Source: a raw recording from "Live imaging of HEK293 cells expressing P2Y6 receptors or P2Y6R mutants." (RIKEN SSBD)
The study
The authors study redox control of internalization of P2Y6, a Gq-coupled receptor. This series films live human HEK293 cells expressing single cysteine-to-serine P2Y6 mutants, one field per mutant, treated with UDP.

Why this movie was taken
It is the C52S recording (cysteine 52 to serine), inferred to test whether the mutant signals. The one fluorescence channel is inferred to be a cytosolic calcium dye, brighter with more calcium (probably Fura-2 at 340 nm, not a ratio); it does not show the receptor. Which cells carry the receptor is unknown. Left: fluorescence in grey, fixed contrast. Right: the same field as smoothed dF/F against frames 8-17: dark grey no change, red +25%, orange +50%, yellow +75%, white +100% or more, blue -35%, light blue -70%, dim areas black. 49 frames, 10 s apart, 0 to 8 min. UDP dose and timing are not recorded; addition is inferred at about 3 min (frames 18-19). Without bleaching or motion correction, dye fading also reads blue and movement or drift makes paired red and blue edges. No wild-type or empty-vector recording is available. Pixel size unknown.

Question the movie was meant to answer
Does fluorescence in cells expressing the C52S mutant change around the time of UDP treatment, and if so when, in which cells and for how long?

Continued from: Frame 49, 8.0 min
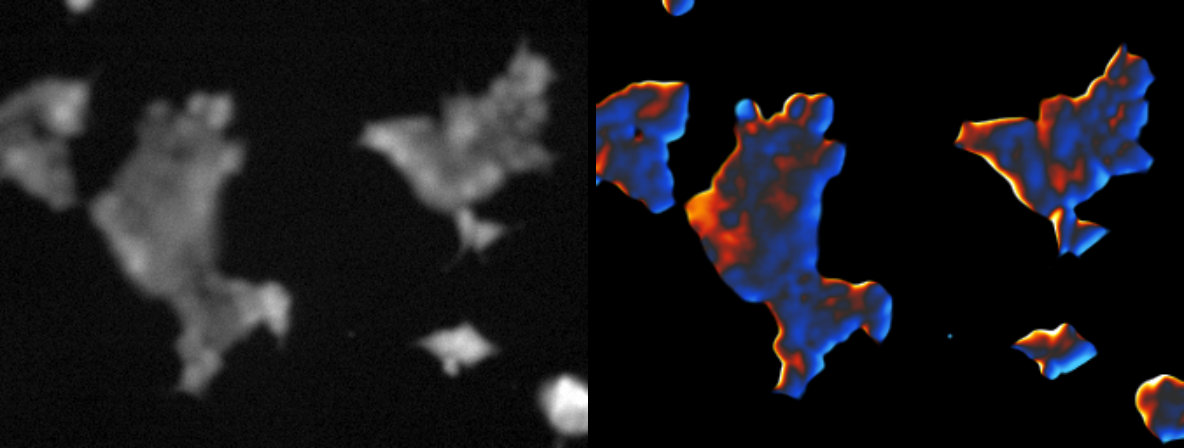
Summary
P2Y6 normally couples UDP to Gq: phospholipase C makes IP3, the endoplasmic reticulum releases calcium, store-operated entry can prolong the rise, and pumps reverse it. The presumed calcium dye shows only this last step. Until 2.7 min the HEK293 cells stay near rest, apart from a few small, probably spontaneous rises of about 5-12%. The field jolts at 2.8 min, perhaps during UDP addition. By 3.0 min part of the large island responds: about 55-70% in its outer flank and about 40-50% at its upper margin, lower tail and a band at the opposite margin. Separate islands gain about 15-27%, and one cell at the field's border about 40%; most of these gains fade within a minute. In the large island calcium then falls and rises repeatedly, with neighbours in different phases, and one flank cell still spikes until about 6.3 min. Most responders return to baseline, but the flank keeps a sagging plateau, about 25-35% at its tip and 15% below it at 8.0 min. Store-operated entry and continued IP3 release probably sustain it.

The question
Partly answered. Fluorescence rises between 2.8 and 3.0 min, close to the inferred UDP addition, in a subset of cells, most strongly in the large island. About a fifth of the cell area gains more than 20%. The outer flank stays raised for at least five minutes, beyond the end of recording; most other cells recover earlier, and much of the large island's lower half never responds. Recordings of C46S, C77S, C119S and C148S begin in the same 10 s interval, C148S without any jolt, so jolt-released nucleotides are a less likely cause. They respond over somewhat more of the cell area (28-37%), but one field per mutant cannot rank signalling strength. Wild-type HEK cells gave no significant calcium response to UDP up to 10 µM in one study, though a response to 100 µM is reported (PMC13669135), and the dose here is unknown. C52S therefore probably signals, but without wild-type and empty-vector cells the receptor is not proven.

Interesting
1. One cell inside the active flank rises only about 15% at 3.0 min, is at baseline by 3.8 min and stays there beside raised, spiking neighbours. It may have little receptor, and calcium does not visibly recruit it. I am fairly confident of the pattern, less of the cause. A tagged receptor, followed by ATP or ionomycin to check dye and stores, would test this.

2. C52S responders oscillate, adjacent flank cells in opposite phase, near every 20 s; non-responders in the same field do not, and the four other mutants do so far less. Low or intermediate IP3 drive could favour oscillation, but this is a guess from one field. The oscillation is well supported; its period is not. Imaging at 1 s or faster, over a range of UDP doses and in calcium-free medium, would test it.

3. Two patches rise by about 8-12% near 1.8 min, before UDP, in regions that respond strongly later. Self-released nucleotides or basal receptor activity could drive them. My confidence is low to moderate, since the rises are weak. Apyrase, a P2Y6 antagonist and empty-vector cells would distinguish these sources.

